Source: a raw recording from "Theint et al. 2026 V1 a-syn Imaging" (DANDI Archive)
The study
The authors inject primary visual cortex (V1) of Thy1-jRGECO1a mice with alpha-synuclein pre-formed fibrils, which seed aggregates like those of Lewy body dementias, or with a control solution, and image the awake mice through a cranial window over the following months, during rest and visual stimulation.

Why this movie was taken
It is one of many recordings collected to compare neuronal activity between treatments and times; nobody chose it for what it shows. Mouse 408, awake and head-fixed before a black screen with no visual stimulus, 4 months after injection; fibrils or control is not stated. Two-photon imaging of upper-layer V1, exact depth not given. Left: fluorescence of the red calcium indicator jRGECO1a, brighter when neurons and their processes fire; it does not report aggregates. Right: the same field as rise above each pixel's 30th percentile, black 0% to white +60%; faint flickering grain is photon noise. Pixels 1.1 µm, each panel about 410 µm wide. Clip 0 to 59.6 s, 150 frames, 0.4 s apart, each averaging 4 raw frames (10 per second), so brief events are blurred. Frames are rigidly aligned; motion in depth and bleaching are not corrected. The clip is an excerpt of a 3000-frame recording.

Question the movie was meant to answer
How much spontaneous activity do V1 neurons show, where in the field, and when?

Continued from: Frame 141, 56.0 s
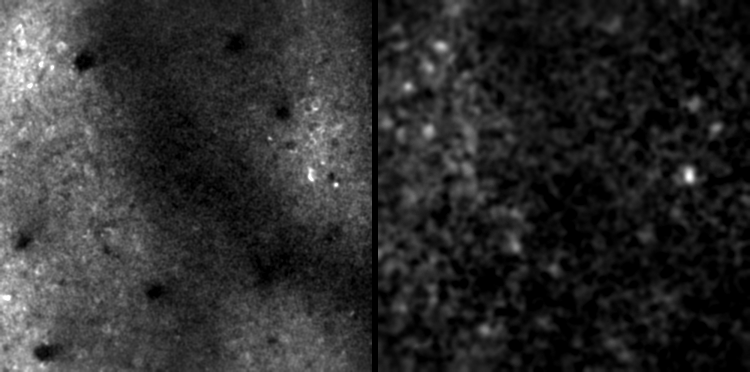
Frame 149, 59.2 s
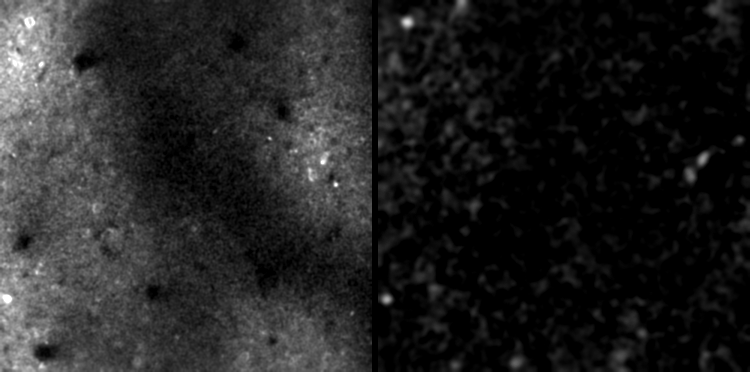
Neurons left of the vessel shadow fire in brief turns during the longest spell of raised neuropil, then the field quiets. The left neuropil stays about 4 to 9% above baseline from 56.0 to 58.8 s, probably because shared drive continues, while the right dips to near baseline at 57.2 s and recovers at 57.6 s. At 56.4 s the 56.0 s sites give way to two others about 30 µm apart. By 57.2 s a separate cluster is active lower down. Its brightest member has a soma outline and is gone by 57.6 s, whereas a weaker neighbour fades through 58.0 s, so they do not follow one shared course.

The clearest firing is in a left-edge neuron, the one that fired at 30.0 and 33.6 s. It is strong from 57.6 to 58.4 s, with a ring in the raw fluorescence, and still raised at 58.8 s. Repeated spikes would explain this persistence.

By 59.2 s the neuropil is dark, especially on the right. The upper-left neuron that fired at 18.0 s is active again, and the crescent-shaped right-hand soma is weakly raised beside another bright site. Activity remains sparse and mostly asynchronous, without revealing the treatment.

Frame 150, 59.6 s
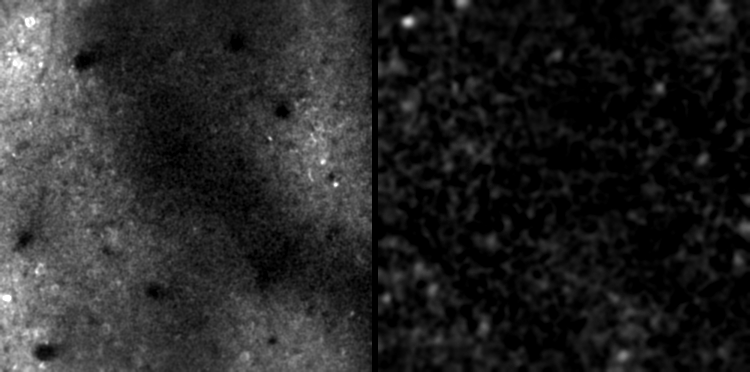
Most neurons stay near baseline as the clip ends, and the few raised sites are turning over again. The upper-left ring-like soma and a site at the top edge remain raised. This soma holds its signal for a second frame; with a sensor that halves in under 200 ms in these mice (PMC6181368), it probably goes on spiking or has fired a second time.

On the right, the crescent-shaped soma falls to near baseline and its neighbour dims, while neuropil returns only faintly. The left-edge neuron that fired until 58.8 s is now at baseline in both raw fluorescence and rise. A different left-edge cell, about 190 µm below it, stays bright in raw fluorescence although its rise is now weak, so brightness alone does not indicate firing. A small ring-like soma near the bottom edge, the upper of the touching pair seen at 10.0 s, is outlined as it rises and is probably firing again. The weak lower-left spots barely exceed noise.

Over the minute, spontaneous firing was sparse and scattered, in bursts from one frame to about two seconds, with a few moments when many cells and their neuropil rose together.

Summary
Pyramidal neurons in upper-layer V1 receive recurrent, thalamic and arousal-related input. When they spike, calcium enters and jRGECO1a brightens, then fades as calcium is cleared, with a half-decay of about 110 to 180 ms in anaesthetised Thy1-jRGECO1a mice (PMC6181368). Without a visual stimulus, this network fired sparsely, with different cells taking turns, interrupted by short shared bursts. The first came at 1.2 to 2.0 s, when the neuropil rose on both sides with about eight active sites; an upper-right neuron then stayed bright until 3.6 s and re-fired at 5.2 and 7.6 s. Another upper-right neuron fired from 11.2 to 12.4 s, and an upper-left one at 17.6 to 18.4 s and again at 59.2 s. A right-hand group and its neuropil rose at 24.0 to 24.4 s. Left-sided bursts followed at 42.8 to 43.2 s and 47.6 s, the latter the broadest; it passed to other cells at 48.0 s and ended by 48.4 s. The left neuropil stayed raised from 56.0 to 58.8 s. Neuropil fell quickly across the field at 10.0, 13.2, 15.2, 24.8 and 48.4 s, while the tissue pattern and steady specks stayed the same, so these drops probably reflect ending activity. Only a few sites were raised at 59.6 s.

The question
The movie answers largely for this one minute. Spontaneous activity was sparse: a typical frame had about two sites more than 30% above baseline, rising to about 8 at 1.6 s, 10 to 12 at 24.0 to 24.4 s, 10 at 43.2 s, and 17 then 9 at 47.6 to 48.0 s. It occurred on both sides of the vessel shadow, favouring the right at 24.0 s and the left at 43.2, 47.6 and 56.0 to 58.8 s, with no wave crossing the field. Quiet frames include 0.4, 15.2 and 46.4 s. Rates per neuron remain approximate because the shadow may hide weak signals, each frame averages 0.4 s, and small local focus changes cannot be excluded. One minute from one mouse of unstated treatment cannot show an effect of fibrils.

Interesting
1. The neurons and neuropil left of the shadow rose together at 47.6 s, by about 13% in the neuropil, against 4% on the right. This could be local or arousal-related shared input. I am confident of spiking in the brightest cells, less so of the source of shared input. Pupil and running records, with fast imaging, would test it.

2. The neuropil rose and fell across the field by several percent, often within one 0.4 s frame, with left and right usually changing together and neither side leading. Vessel outlines, tissue pattern and steady specks did not change with it, which argues against depth shifts and against changes in laser power. Neuropil fluctuations unrelated to stimuli are coherent over at least 200 µm in mouse V1 (PMC5519560). Shared synaptic drive is the likely cause. A calcium-insensitive fluorophore and behaviour video would test it.

3. One right-hand soma, seen as a crescent around a dim nucleus, brightened in at least a dozen separate episodes, independently of the neuropil. It may be unusually excitable or receive strong private input. I am confident that it is a firing cell, but not of why it fires so often. Following it across the full recording and over months, then staining for phosphorylated alpha-synuclein, would help.

